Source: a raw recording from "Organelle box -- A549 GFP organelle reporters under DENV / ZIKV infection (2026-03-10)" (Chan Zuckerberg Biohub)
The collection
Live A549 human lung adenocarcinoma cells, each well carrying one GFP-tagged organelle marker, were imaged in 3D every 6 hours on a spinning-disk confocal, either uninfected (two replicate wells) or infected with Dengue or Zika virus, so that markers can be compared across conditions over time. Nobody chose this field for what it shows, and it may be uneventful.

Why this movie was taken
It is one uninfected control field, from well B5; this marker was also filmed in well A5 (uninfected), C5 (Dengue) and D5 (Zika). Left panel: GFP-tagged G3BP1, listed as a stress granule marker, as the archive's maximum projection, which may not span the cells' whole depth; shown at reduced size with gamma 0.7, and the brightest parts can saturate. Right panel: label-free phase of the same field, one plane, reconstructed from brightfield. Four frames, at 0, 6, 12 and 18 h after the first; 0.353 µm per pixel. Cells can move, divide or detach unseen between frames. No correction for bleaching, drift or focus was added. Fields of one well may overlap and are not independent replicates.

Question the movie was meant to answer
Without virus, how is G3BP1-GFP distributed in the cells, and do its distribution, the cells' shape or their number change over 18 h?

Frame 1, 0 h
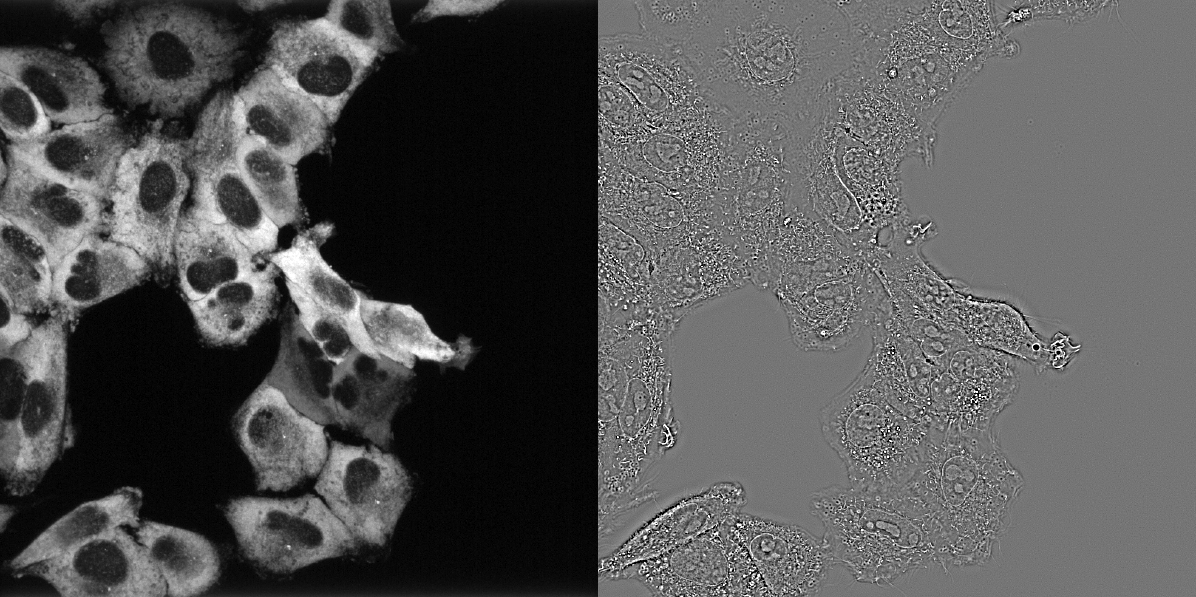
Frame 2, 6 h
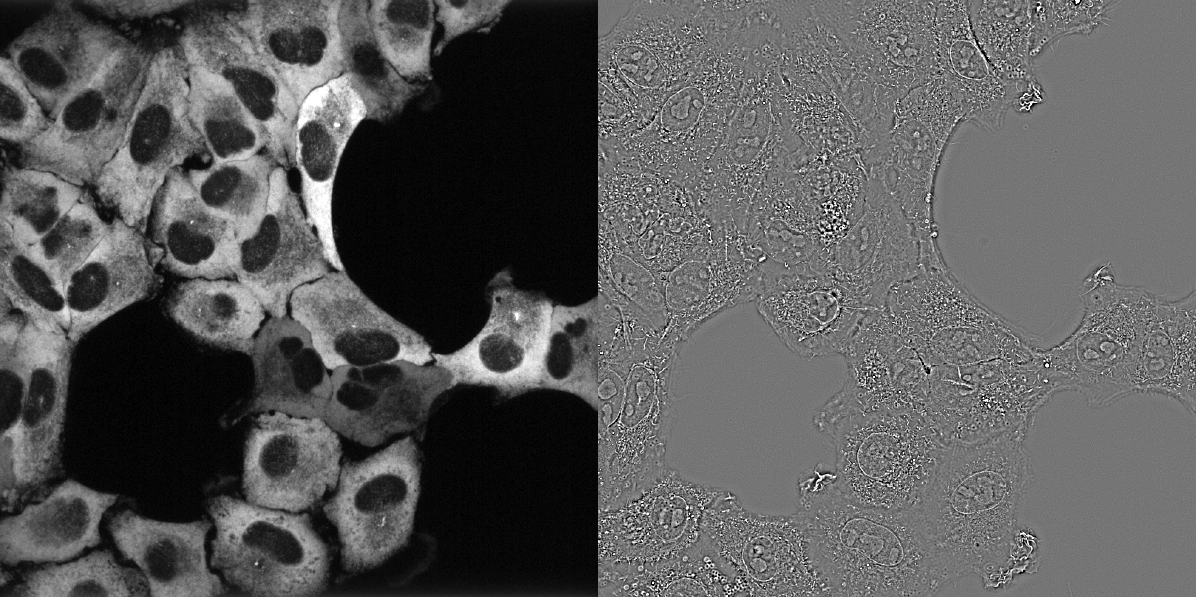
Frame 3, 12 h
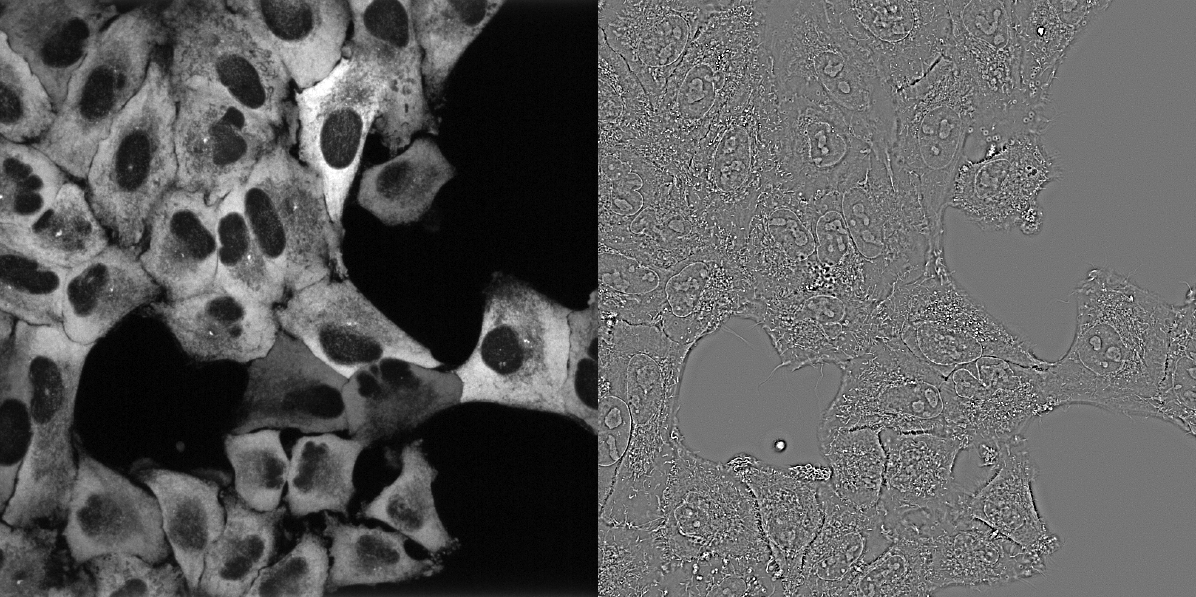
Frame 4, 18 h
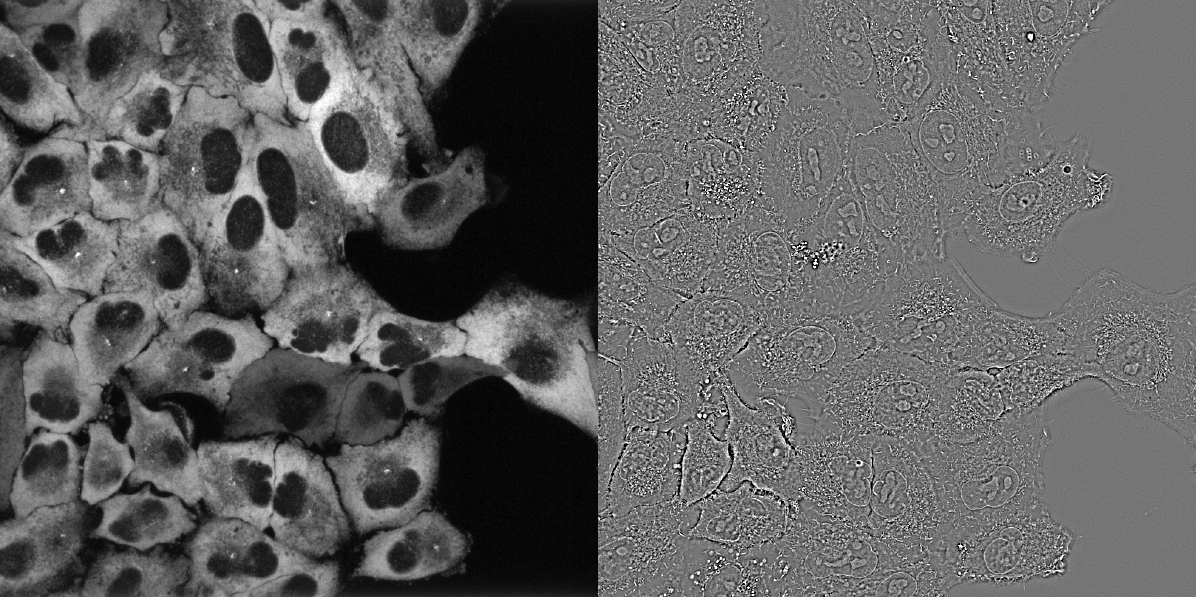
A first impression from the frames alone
Largest punctum sits in the brightest cell and is gone six hours later as that cell widens. Seen: at 6 h the field's brightest, stretched cell has an unusually large bright punctum beside its nucleus. At 12 h the probable same cell is broader, has a larger oval nucleus and no comparable punctum. Known: G3BP1 condensation depends on concentration and RNA availability. Inference: narrow shape or reduced volume could raise the cytosolic concentration and favour a reversible condensate, which dissolves on spreading. Against this, narrow bright cells at 0 h lack an equally large punctum, and projection depth, saturation or clearance of an aggregate could explain the loss.

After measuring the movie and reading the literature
Ordinary bright spot beside nucleus vanishes between frames
In one uninfected lung-cancer cell, a bright G3BP1 spot beside the nucleus is gone from the image six hours later as the cell broadens, but similar spots were scored in 64 of 143 uninfected cells, and four frames cannot show whether cell shape or protein concentration made it vanish.

First, what could not be tested: there are no z-planes, no centrosome marker, no volume measure and no frames within the 6 h gap, so neither cause nor location is established. One test also went partly against an ordinary reading: cells with a focus are modestly brighter than cells without (0.457 vs 0.386, p=0.008, AUC 0.63).

What is seen: at 6 h the bright edge cell has a real, compact G3BP1-GFP focus beside its nucleus. By 12 h the probable same cell is broader (792→1033 µm², aspect ratio 2.95→1.94, nucleus 176→224 µm²) and the perinuclear zone has no such focus. The 6 h focus pasted there outshone every real spot in 300 of 300 trials at 12 h and again at 18 h. Over the whole cell the paste test was inconclusive (52-57%), so a focus lying against the nuclear rim could be missed. The maximum projection, which may not span the cell, could alone produce this loss; saturation and gamma did not create the spot, though saturation limits its size.

'Largest' fails: another focus in the frame looks as large or larger, and the index ranks third of 87 isolated puncta in four uninfected fields.

Such foci were scored in 64 of 143 cells in five frames of four uninfected fields from both wells, one field counted twice. Fewer than half the cells show one, so I do not call it a feature of every cell. In the main movie, 10 of 12 followed intervals kept a focus and two cells gained one (matched by eye). Both losses were in the two brightest cells, which suits the condensate idea; in the second, the blurred nucleus at 18 h also suits a depth change.

Concentration remains possible at about 15%. The brightness difference is significant in only one of five frames and reversed in another, with scoring that favours bright cells. Focus flux hardly follows local brightness (rho 0.18, p=0.09). The index cytosol after loss is still brighter than around most large foci, and the second bright cell kept its focus at 12 h. Canonical stress granules are unlikely: the infected fields show far more spots with the same detector.

The record has no paper. The nearest known result opened is two GW/P bodies at the centrosome (PMC3179929); concentration-dependent G3BP1 condensation is also known (PMC10824102). What is left is a descriptive count of juxtanuclear G3BP1-GFP foci in unstressed A549. Interest is low until z-stacks with a centrosome marker are imaged.

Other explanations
1. Reversible concentration- or volume-driven condensate (first reader): about 15%, raised after a new test. For: cells with a focus are modestly brighter (local 85th percentile 0.457 vs 0.386, p=0.008, AUC 0.63, 64 vs 79 cells), and both followed losses were in the two brightest cells. Limits: the effect is individually significant in 1 of 5 frames and reversed in another (0.30 vs 0.38, p=0.74); cells share fields and are pooled; eye scoring and the absolute DoG threshold favour bright cells. Against: punctum flux barely follows local brightness (rho 0.18, p=0.09, n=87; 0.16, p=0.15 without the index); after loss the index cytosol (0.62, 0.54) stays above that near most large foci (0.41-0.57); the second bright cell still had its focus at 12 h. Volume, true concentration and reversibility were not measurable.
2. Out of slab or hidden: about 35%, within the best explanation. Other foci are sharp at 12 h, so field-wide defocus is excluded; depth of this cell is untested.
3. Dispersal or clearance for other reasons: about 20%, within the best explanation; inseparable at 6 h spacing.
4. Different cell: about 7%. Brightest cell in place, nucleus moved about 28 px (10 µm).
5. Canonical stress granules: about 3%. The detector finds 80 and 87 spots in the DENV field at 12 and 18 h, 59-167 in ZIKV at 6-18 h, versus 8-33 in uninfected frames.
6. Saturation or display artefact making the spot: under 3%; saturation does limit its size and flux.

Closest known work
Nearest: PMC3179929 (passages opened), two GW/P bodies (GW182, Ago2) at the centrosome/basal body of astrocytes and synoviocytes, citing the same in U2OS. Same: few RNP foci at a set place by the nucleus. Differs: P-body markers, other cells; the passages returned did not mention G3BP. Left as new: only a descriptive count of G3BP1-GFP foci in unstressed A549, location unproven.
PMC10824102 (passages opened): concentration-dependent G3BP1 condensation in lysate, and threshold lowering in vitro. Same: principle of the first reader's idea. Differs: no spreading cells.
PMC11185092 (passages opened): G3BP1-GFP knock-in HCT116; arsenite granules dissolve on recovery, 400 mM sorbitol induces granules. Differs: imposed stress, granules across cells.
PMC7948973 (passages opened): review of hyperosmotic phase separation; no spontaneous-spreading case in the passages read.
PMC6070812 and PMC6627235 (term searches only, no match for G3BP).

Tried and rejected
Missing and not runnable: z-planes, centrosome or P-body marker, volume, frames inside the 6 h gap, untagged control. A median-background detector picked up membrane and nuclear edges. Automatic nuclei missed many cells, so its counts and distances are not used; the eye count with a stated threshold replaced it, and two foci seen by eye failed that threshold. The first insertion test was confounded by nuclear rims and repeated in the perinuclear zone. My first draft said foci were carried by 'many' cells and that concentration had little support; the count (under half) and the brightness test (p=0.008) made me narrow both. Bleaching does not explain the loss: the field median is nearly constant.

